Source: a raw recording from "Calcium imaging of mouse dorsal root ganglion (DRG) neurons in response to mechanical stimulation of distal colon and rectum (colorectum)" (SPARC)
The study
The authors image sensory neurons in mouse dorsal root ganglia (DRG) kept alive ex vivo and still connected to the distal colon and rectum (colorectum), to characterise how colorectal afferents respond to mechanical and chemical stimuli and where they lie across ganglia.

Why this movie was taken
It is one of many raw recordings, collected ganglion by ganglion and stimulus by stimulus, and was not chosen for what it shows. It films the L1 DRG of a female mouse, 19.7 weeks, zymosan group. VGLUT2 sensory neurons express GCaMP6f (brighter when calcium rises); widefield. The stimulus, read from the file name, is probably graded distension (steps from 15 to 60 mmHg); onset times are not recorded. Only a small share of a ganglion's neurons serve the colon. Top panel: fluorescence, reduced in size. Bottom panel: the same field, aligned, showing each spot's rise over baseline relative to its surroundings (black none, white 4%), lightly smoothed; it hides field-wide changes, and movement, focus shifts or debris can light it up. 175 frames, 0 to 34.8 s, one kept in 12 of 2100, so brief events can be missed. Scale not recorded.

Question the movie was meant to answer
Do any neurons in this ganglion change their calcium signal during the stimulus, and if so, which and when?

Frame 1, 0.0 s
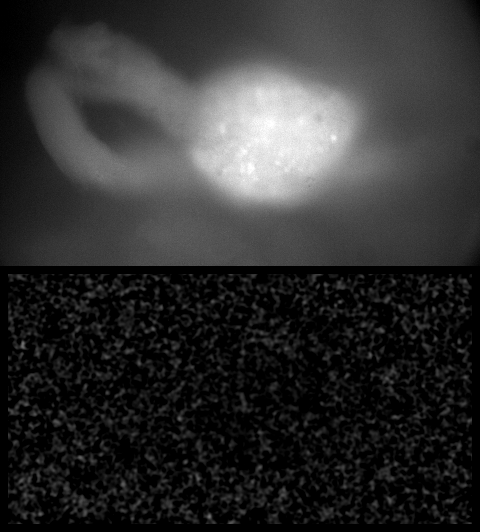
The L1 dorsal root ganglion sits here as a compact, glowing mass of sensory cell bodies, with dimmer nerve or root bundles, probably including the dorsal root, looping away on one side and a fainter trunk leaving the other. Each neuron sends one axon branch to the periphery and another to the spinal cord. In colorectal afferents, stretch of the gut wall depolarises the endings. If spikes invade the soma, voltage-gated calcium channels open and GCaMP6f brightens within a fraction of a second, then fades more slowly as calcium is cleared. Distension, if that is the stimulus, tests which few neurons here serve the colon and at what pressure they fire. Zymosan, a yeast-wall preparation, is used in other work to sensitise these afferents, so thresholds may be lowered.

At this moment the ganglion shows no detectable activity: the rise-over-baseline map has only fine speckle, equally present outside the tissue, with no soma-sized spot. The handful of brighter somata in the ganglion therefore differ in resting brightness, through more GCaMP, higher resting calcium or a shallower position, and are not evidence of firing. Out-of-focus glow from deeper cells blurs most neighbours together, so a weak response in a deep neuron could be missed.

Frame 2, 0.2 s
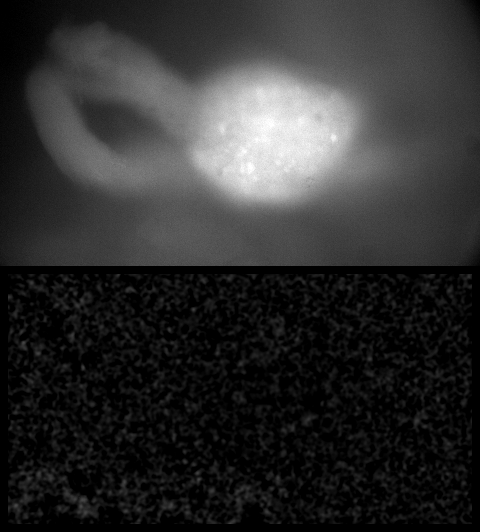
The ganglion's neurons stay quiet over this fifth of a second. No cell body rises above its surroundings on the map, and the same few bright somata keep their resting glow, which fits the view that their brightness reflects reporter level, resting calcium or depth rather than firing. A spike burst reaching a soma should lift GCaMP6f within this interval, so any shallow neuron firing strongly would probably have begun to show. A single spike or a deep cell could still be lost in the glow.

The faint patchy rise beyond the ganglion, in the background below the looping bundles, has no cell bodies under it, so it is more likely drifting out-of-focus light than calcium. Either the colorectal endings have not yet been stretched enough to fire, or the few colonic neurons here are not responding; without an onset time the two cannot be separated.

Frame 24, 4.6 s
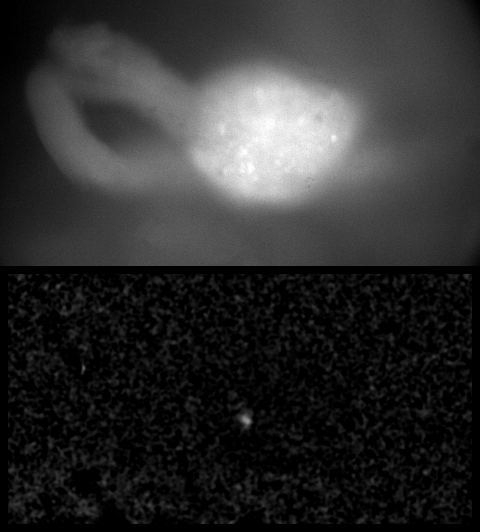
One neuron has begun to respond. Between 1.6 and 2.4 s a single soma-sized spot appears on the map within the cluster of bright cell bodies on the root-loop side of the ganglion. It strengthens by 3.2 s and is still up at 4.6 s. Neighbouring bright somata in the cluster stay dark on the map, and a focus shift or movement should have lit several of them, so calcium entry in this one cell is the better reading.

GCaMP6f in these ganglia can resolve single spikes up to about 4 per second in other work [PMC6513768], so one spike's signal would have faded within the two-second hold. A climb followed by a hold therefore suggests repeated firing, with calcium entering about as fast as it is cleared. The rise is only about 3%, probably diluted by glow from cells above and below. It could be a colonic afferent firing under maintained stretch, but the ganglion has not shifted since the start and nothing else marks a distension, so spontaneous firing is at least as likely. The flickering sliver on the loop's edge is probably slight movement.

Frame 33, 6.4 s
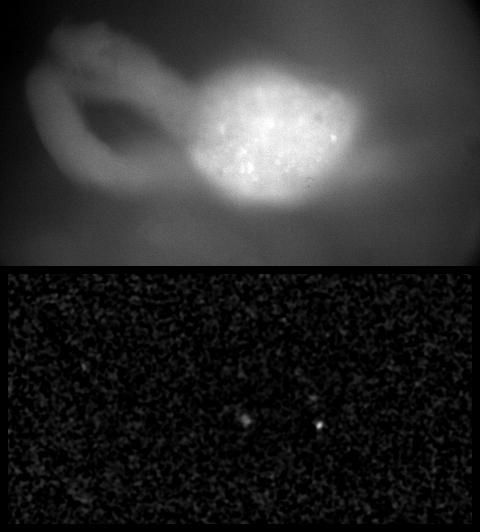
A second neuron has started to respond, on the trunk side of the ganglion, well away from the first. Its soma is dark at 6.0 s and the brightest spot on the map at 6.4 s, so calcium entered within 0.4 s, far faster than the first cell's climb. Such a jump suggests an abrupt burst of spikes invading the soma. The spot is compact, probably because this cell is shallow and less diluted by glow from below.

The ganglion itself shifts very slightly at about 6.0 s, just as this cell fires. A pull on the nerve when the colorectum fills could move the tissue and stretch this afferent's endings together, so an evoked burst is plausible. The shift is far too small to create so bright and isolated a spot.

A third neuron, nearby on the trunk side, was already building calcium: its faint spot appears at about 4.8 s and has grown by 6.0 s, before the shift. Its start and the first neuron's, near 2 s, therefore do not follow the movement and may be spontaneous. The first neuron held its rise until about 6.0 s and is dimmer by 6.4 s, so its firing may be slowing. Most of the ganglion stays quiet.

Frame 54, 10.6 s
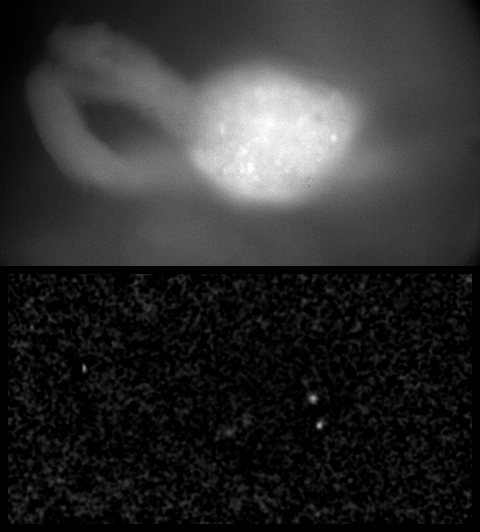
The second neuron is firing in separate bursts, while its neighbour on the trunk side, now convincingly a third responder, builds calcium steadily. The second soma peaks around 7.2 s at roughly 10% above baseline, fades almost to baseline by 9.6 s, is bright again at 10.0 s and already dimmer at 10.6 s. Calcium therefore entered quickly, was cleared within about two seconds once spiking slowed or stopped, then entered again. The third soma's gradual climb instead suggests continued firing, with entry slightly ahead of clearance. Because these two close cells follow different courses, a shared focus shift or movement is unlikely to explain them.

The ganglion stays in its slightly shifted position until about 10.4 s, then returns. If that marks a filling of the gut, the second neuron fired at its start and fell nearly silent while it was held, as a rapidly adapting afferent would. Its next burst begins at about 9.8 s, before the return, so a wall contraction or spontaneous firing is needed to explain that one.

The first neuron has declined to a faint remnant, so its firing has slowed, perhaps by adaptation. Most neurons remain quiet.

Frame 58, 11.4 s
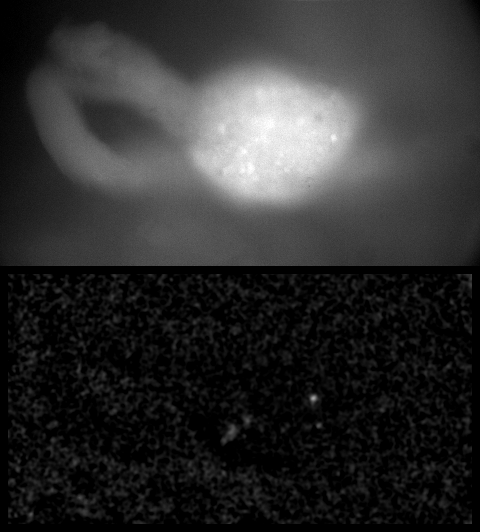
The second and third neurons are now clearly diverging. In the second, calcium is being cleared: its spot fades steadily and is a faint remnant by 11.4 s, just over a second after its latest peak, so this burst has probably ended or slowed sharply. Its neighbour, the third neuron, keeps its rise throughout and is near its maximum, which suggests it is still firing, with entry roughly matching clearance. The tissue has already returned to its starting position, so the third neuron's firing does not depend on whatever displaced the ganglion.

In the root-loop-side cluster a new, elongated patch grows from about 11.0 s. It lies beside the first neuron, whose own faint remnant is the weaker spot next to it, so this is a separate source and possibly a fourth responder. The patch is broad rather than a clean soma, as a deep neuron's light would be. However, the bright cells have softened slightly while it grew, so a focus shift could also produce it. Most other neurons remain quiet.

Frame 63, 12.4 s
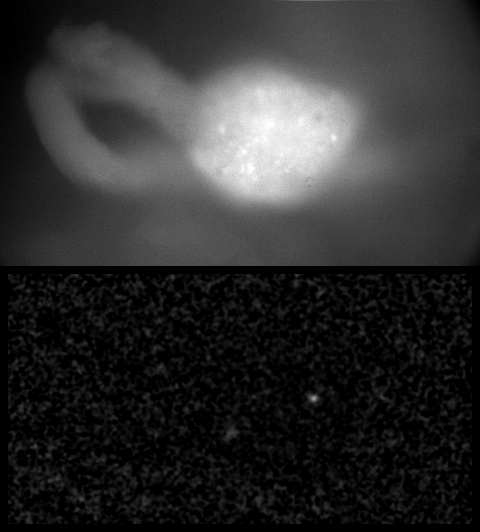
The third neuron now has the clearest response. Its soma is only slightly below its peak, so calcium entry probably still nearly matches clearance and the cell is still firing. The second neuron has finished its burst: its remnant drops into the background speckle by about 12.4 s, a little over two seconds after its peak. No new burst has followed so far.

In the root-loop-side cluster, the broad patch beside the first neuron dims only slightly and persists at 12.4 s, although the bright somata have regained crispness and the diffuse rise outside the ganglion has subsided. A brief focus shift should have taken the patch with it, so calcium in a fourth, probably deeper neuron is now the better reading, though its blurred shape keeps this uncertain. The first neuron's own remnant is fading separately, as residual calcium is cleared. Most other neurons stay quiet.

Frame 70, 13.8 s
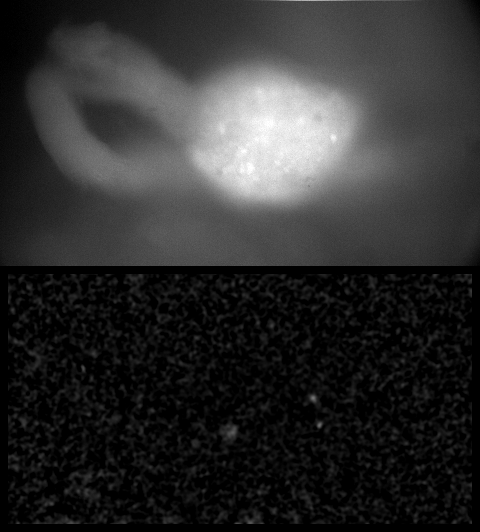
A third burst has begun in the second neuron. Its compact spot is lost in the speckle at 12.4 s, returns between 12.8 and 13.2 s, and persists to 13.8 s. The rise, under 3%, is weaker than its earlier ones, so fewer spikes probably reached the soma. The ganglion shifts slightly again at about 13.0 s, in the same direction and by about as much as at 6.0 s, so two of this cell's three bursts have now begun as the tissue moved. If the movement marks the gut being filled, these bursts are probably evoked by the onset of stretch; the one near 9.8 s is not explained this way.

The third neuron's rise has slipped since 12.8 s without disappearing, so its firing may be slowing and clearance is starting to win, perhaps by adaptation. In the root-loop-side cluster, the broad patch beside the first neuron is still up at 13.8 s while the first neuron itself has faded out. It has now lasted more than two seconds through changes in focus and position, which supports sustained firing in a fourth, deeper neuron.

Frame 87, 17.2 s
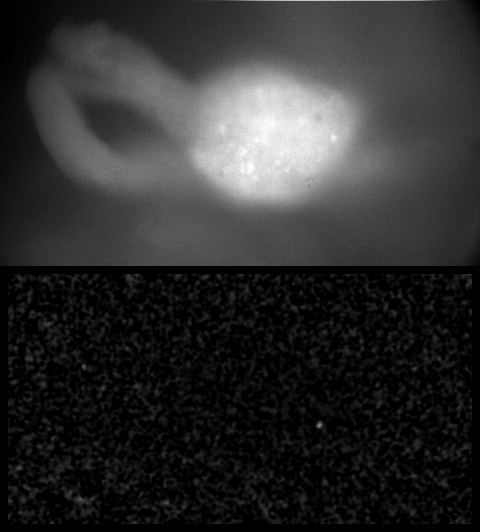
The second neuron has fired again and is now the only clear responder. Its spot is faint from 14.4 to 14.8 s, returns at 15.0 s, is bright at 15.6 s, peaks near 16.8 s and is already falling at 17.2 s. The previous episode was therefore short, and the new one keeps the rise for about two seconds, which suggests repeated spikes renewing calcium entry.

This episode starts about two seconds after the ganglion's latest small shift, while the tissue is held there, and it begins to fade as the tissue moves back at about 17.0 s. If the shift reports a filled gut, stretch may have sustained this firing and its release ended it, with wall contractions a possible trigger for the late start; spontaneous bursting remains possible.

The third neuron's long response is ending: its spot has lost half its strength between 15.0 and 15.6 s and is only a trace by 17.2 s, as expected if firing stopped and calcium was cleared. The broad patch of the possible fourth neuron fades over the same period. The second cell brightens meanwhile, so lost focus is a poor explanation.

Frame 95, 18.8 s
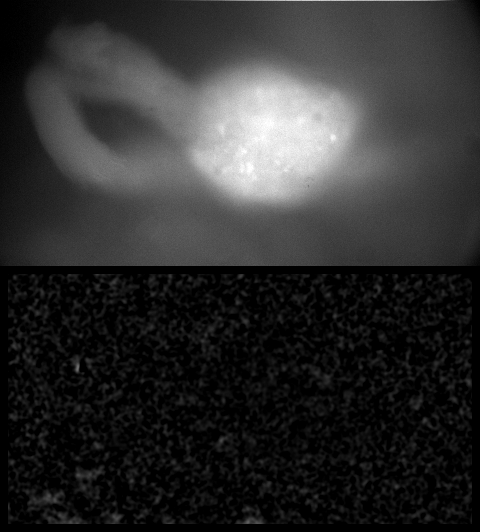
The second neuron has ended its latest burst, leaving the ganglion without a convincing responder. Its soma still shows a rise at 17.4 s, is weaker at 18.0 s and sinks into the speckle by about 18.6 s. Spiking has probably stopped or become too sparse to offset clearance by pumps and buffers. The fade followed the ganglion's return to its starting position at about 17.0 s, as expected if the gut had been relaxed.

The ganglion then jumps to a new position at 18.6 to 18.8 s, about twice as far as on the two earlier occasions. Three displacements of this kind, each of the first two held for about four seconds and the third larger, look like successive distension steps tugging on the nerve; published recordings of this type used four steps of 5 s each [PMC6513768]. No neuron has visibly answered the newest one yet. A weak root-loop-side spot at 18.6 s and the flaring loop-edge sliver accompany the jump, so I attribute them to movement. The third neuron has nothing beyond a faint flicker.

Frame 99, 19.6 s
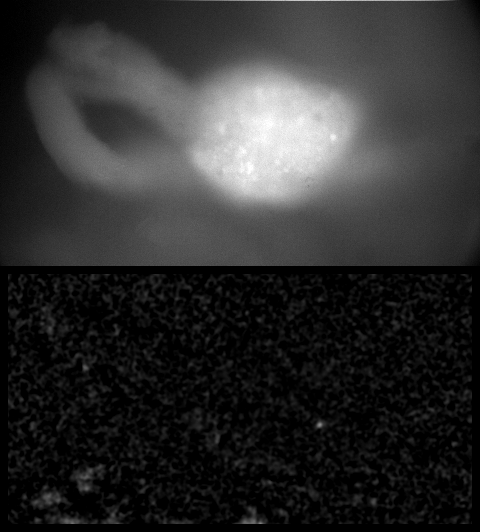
The second neuron has started another burst, so its silence was a pause rather than the end of its activity. Its compact spot is absent at 18.8 s, clear by 19.2 s and already dimming at 19.6 s. This fast rise suggests that closely spaced spikes reached the soma and opened calcium channels, then slowed within half a second.

The burst begins within about 0.4 s of the ganglion's third and larger displacement. Three of this cell's five bursts have now started as the tissue moved, which is more than irregular bursting would readily give by chance. If the displacements are distension steps, the neuron behaves like a rapidly adapting mechanoreceptor that signals the onset of stretch. That would suit an L1 cell: splanchnic stretch-sensitive and mesenteric afferents adapt quickly in other work [PMC6288476]. The remaining two bursts, near 9.8 and 15 s, fell while the tissue was held, so wall contractions or spontaneous firing must add to it. The third neuron shows no renewed response, and the faint root-loop-side patch at 19.6 s accompanies the movement, so I do not count it as firing.

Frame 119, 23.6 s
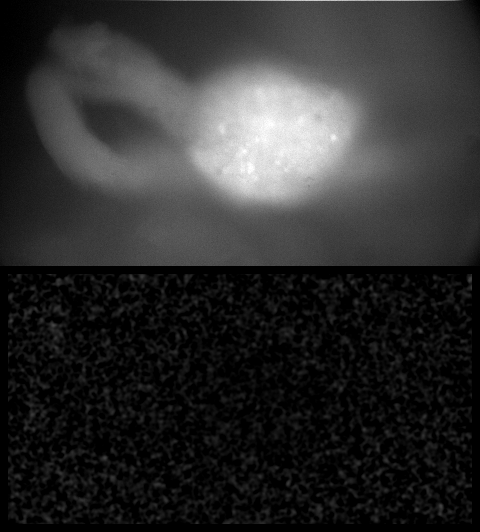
The second neuron's burst is over, and another trunk-side neuron has fired before the ganglion falls quiet. The second cell's spot, still clear at 19.6 s, is nearly gone by 20.6 s, so spiking probably stopped and the small calcium load was quickly cleared, although the ganglion stays displaced until about 23.4 s.

A compact spot then appears farther from the root-loop cluster, several cell widths from the third neuron, so it is a fifth responder, counting the broad root-loop-side patch as a fourth. It is faint from 20.4 s, jumps at 21.4 s, holds about a 2% rise until 22.8 s and fades to a trace by 23.6 s. The hold of more than a second suggests repeated spikes rather than one. It begins nearly two seconds after the displacement and fades mostly as the tissue moves back, which fits a neuron needing sustained stretch, though one episode cannot establish this. The jump at 21.4 s came while the tissue was still, so movement did not create it.

A spot in the root-loop-side cluster flickers from frame to frame at the edge of a bright cell, so I do not count it as firing.

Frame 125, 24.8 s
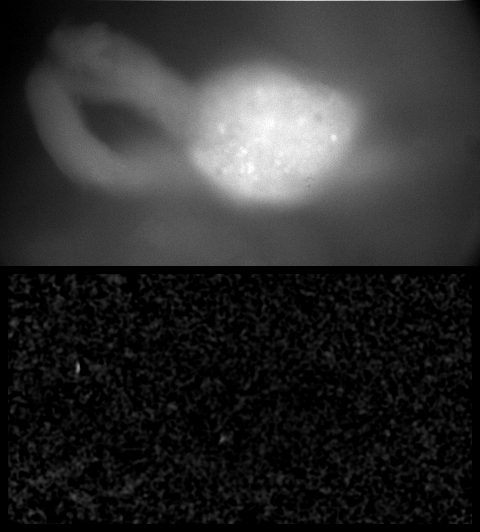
The trunk-side neurons remain silent, and the ganglion is back in its starting position after the third displacement. The second neuron has shown no convincing rise since about 20.6 s. If the displacements are distension steps, this silence is expected of a rapidly adapting afferent: it adapted during the held step and has no new stretch to signal now that the pressure is off. A spontaneous burster in a lull would look the same. The fifth responder's calcium has sunk to a trace since its firing near 22 s.

A small spot in the root-loop-side cluster appears at 24.2 s, nearly vanishes at 24.6 s and returns at 24.8 s. It lies well away from the first neuron, on the edge of a bright cell, and the same place has flickered on and off throughout, faster than calcium in these cells clears. It is therefore probably edge jitter rather than firing, as is the loop-edge sliver that strengthens from 23.8 s.

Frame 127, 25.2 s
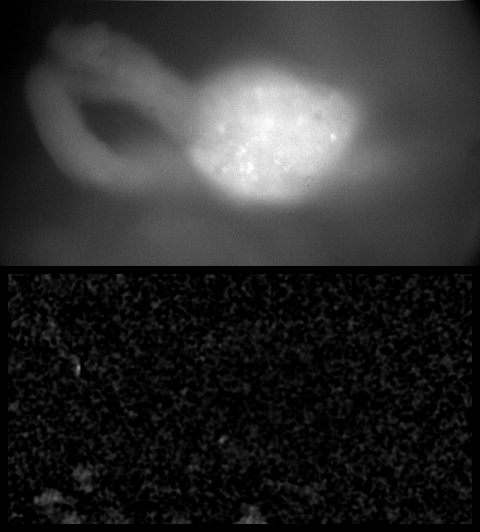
The ganglion has just been displaced again, and its neurons have not yet answered. Between 25.0 and 25.2 s the whole ganglion jumps in the same direction as before, by the largest amount so far, and diffuse patches appear outside it. If the displacements report filling of the gut, this is a fourth and stronger step.

The second neuron, which burst within about 0.4 s of each of the three earlier displacements, shows no rise in this first fifth of a second; it is too early to say whether it will. The small spot in the root-loop-side cluster is brighter at 25.0 s and still present at 25.2 s, but it sits on the edge of a bright cell at a place that has flickered throughout, away from the first neuron, so it is better explained by slight movement than by calcium.

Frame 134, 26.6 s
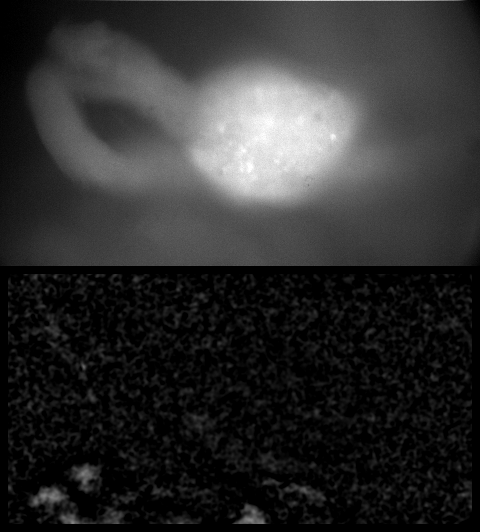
The ganglion is silent, even though it is held in its most displaced position. The tissue has stayed shifted since 25.2 s, and the diffuse patches outside the ganglion persist with it. If this is the strongest distension step, the second neuron's silence is informative: it burst at each of the three smaller displacements but shows no rise above the noise in more than a second of this one. Its bursts had already weakened from the first to the later displacements, so the ending or its spike generation may be adapting, or the link between stretch and its firing may be looser than it seemed. Failure of spikes to reach the soma, or firing too sparse to detect, remains possible.

The root-loop-side spot is lost by 25.4 s and flickers faintly at 26.2 s as the tissue moves, so it is not counted as firing. The broad, faint haze at the root side of the ganglion at 26.6 s has no soma shape and fits the displacement too.

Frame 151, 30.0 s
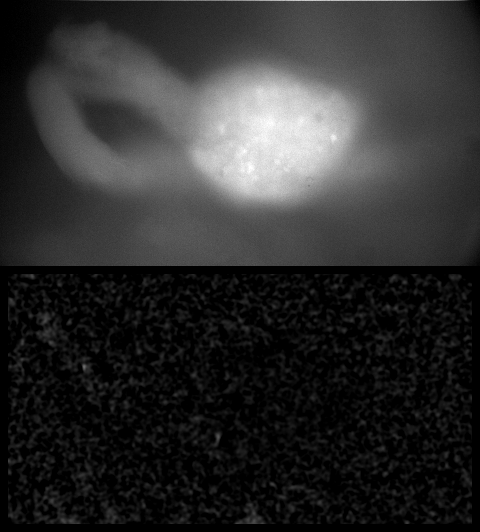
A neuron at the edge of the root-loop-side cluster has fired briefly. Its compact spot lies well away from the first responder, so this is a sixth site. It is absent at 27.8 s, rises from 28.2 s to about 2% by 28.6 to 28.8 s, and holds most of that until 29.8 s, so repeated spikes probably reached the soma. The rise begins three seconds after the displacement, with the tissue nearly still, which makes movement a weak explanation. A late, sustained response to the strongest stretch would look like this, but so would spontaneous firing.

The spot fades by 30.0 s, just as the ganglion returns to its starting position between 29.8 and 30.0 s. The loss could be calcium clearance after the stretch ended, a focus change or both. A thin streak at the ganglion's root-side edge in the same frame is at the place that has flickered throughout and is movement.

On the trunk side the third neuron shows a faint rise from about 29.2 s, and the fifth responder a brief one near 29.4 s. The second neuron stays silent throughout the displacement.

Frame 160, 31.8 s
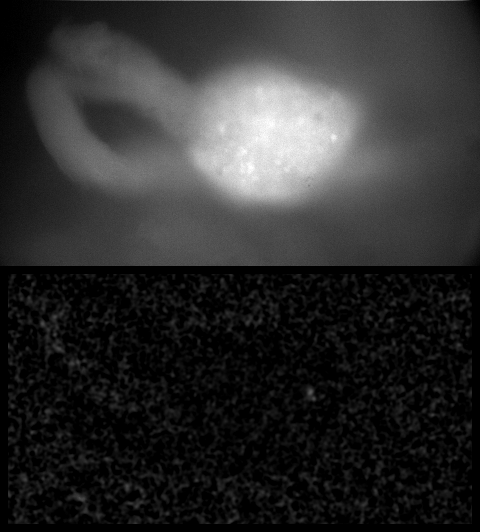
The third neuron is firing again, and a close neighbour joins it. The third neuron's spot, faint at 30.0 s, climbs to nearly 2% by 30.4 to 31.2 s, a gradual rise like its first response, so spikes are probably repeating and calcium is entering slightly faster than it is cleared. From about 31.2 s a second soma lights about one cell width away, and by 31.6 to 31.8 s it is the brighter of the pair while the third neuron fades. This neighbour is a seventh site, silent until now. The two overlap as one elongated spot in the latest frames. The second neuron, which lies several cell widths off, is still silent.

Movement is an unlikely cause: the ganglion is back in its starting position and barely drifting. If the displacements marked distension, both cells are active after the last stretch was released, so this is after-discharge, a response to the emptying or contracting wall, or spontaneous firing. The third neuron's first response also began before the first displacement, which favours spontaneous activity. The root-side streak shrinks to a speck and disappears, so it still does not count as firing.

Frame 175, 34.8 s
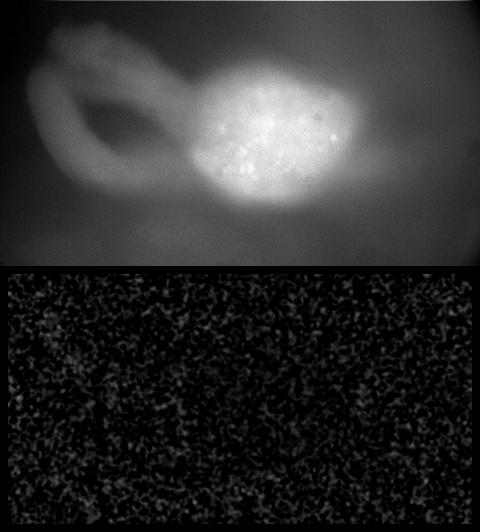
The seventh neuron, beside the third, fires on and then slows, and the recording closes with no strong responder. Its soma dips at 32.6 s, rises to its peak of about 2.7% at 33.2 s, dims by 33.8 s and is a weak remnant at 34.4 s. Spikes therefore probably came in two groups, and calcium was still being cleared at the end. The third neuron fades alongside it. A weaker spot farther toward the trunk, between about 32.2 and 33.6 s, lies where the fifth responder fired near 22 s, so that cell has probably fired again, sparsely. The broad haze along the root loop has no soma shape and probably reflects movement or focus.

The ganglion has not jumped since 30.0 s, so none of this late activity accompanies a new displacement. Overall, five neurons probably responded convincingly, and two root-loop-side sites less so. Only the second neuron's bursts began repeatedly with the displacements that probably mark distension; the others started before, during or after them, so evoked and spontaneous firing are probably mixed.

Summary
DRG neurons carry signals from peripheral tissue to the spinal cord. When spikes invade a soma, calcium channels open and GCaMP6f brightens, then fades as calcium is cleared. The ganglion began quiet. One root-loop-side neuron fired from about 2 s, held its rise to 6 s and faded by 13 s. The second, on the trunk side, fired five bursts starting near 6.2, 9.8, 12.8, 15.0 and 19.0 s, the first raising its signal by about 10%, the last three by under 4%. A third, near it, built calcium from about 4.8 s, peaked near 11 s and decayed to a trace by 17 s. A broad root-loop-side patch (11 to 16 s) was probably a fourth, deeper cell. Others followed: a fifth on the trunk side (21 to 23 s, weakly again near 33 s), a sixth at the cluster's edge (28.2 to 29.8 s), then the third again with a close neighbour, the seventh (30 to 34 s). Most neurons showed no detectable response.

The ganglion itself was displaced four times, at about 6.0 to 10.4, 13.0 to 17.0, 18.7 to 23.4 and 25.1 to 29.9 s, the last two shifts larger than the first two. These are probably the four pressure steps pulling on the nerve: published recordings of this type used 15, 30, 45 and 60 mmHg for 5 s each [PMC6513768].

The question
Yes: five neurons changed their calcium signal convincingly, and two more sites probably did. Onset times were not recorded, but the displacements supply a likely clock. A repeat distension of this ganglion shows nearly the same four displacements and a shear-flow recording shows none. By that clock, the second neuron is the best candidate for a distension response: three of its five bursts began within about 0.4 s of the first three displacements, though none at the fourth and largest. The fifth and sixth sites rose two to three seconds into the third and fourth displacements, once each, which is weak evidence. The first and third neurons started before any displacement, and the seventh fired after the last, so these episodes are better read as spontaneous or after-discharge. Pressure was not recorded, so thresholds cannot be assigned. Deep or weakly firing neurons could be missed.

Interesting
The second neuron behaves like a rapidly adapting afferent that marks the onset of stretch. That fits L1, whose splanchnic afferents adapt faster than pelvic ones and include many mesenteric endings with rapidly adapting responses [PMC6288476]. I am moderately sure: it also fired twice between onsets, was silent at the strongest step, was active during shear flow and had no clear step-locked response in the repeat distension. Recorded pressure and many repeats would test it, and blocking muscle contraction would show whether contractions cause the extra bursts.

Much of the activity ignores the displacements. At the seventh neuron's position, a cell also fired in the repeat recording before its first displacement. I am fairly sure some firing is spontaneous, and zymosan may promote it. Stimulus-free recordings in zymosan and control mice, and cutting the gut nerve, would show where it arises.

The brightest resting trunk-side soma stayed dark on the map while dimmer cells nearby responded. Resting brightness probably reflects reporter level, depth or cell health rather than firing. I am fairly sure it did not respond strongly. Nerve stimulation would show whether it can respond, and retrograde tracing from the colon whether it serves the gut.

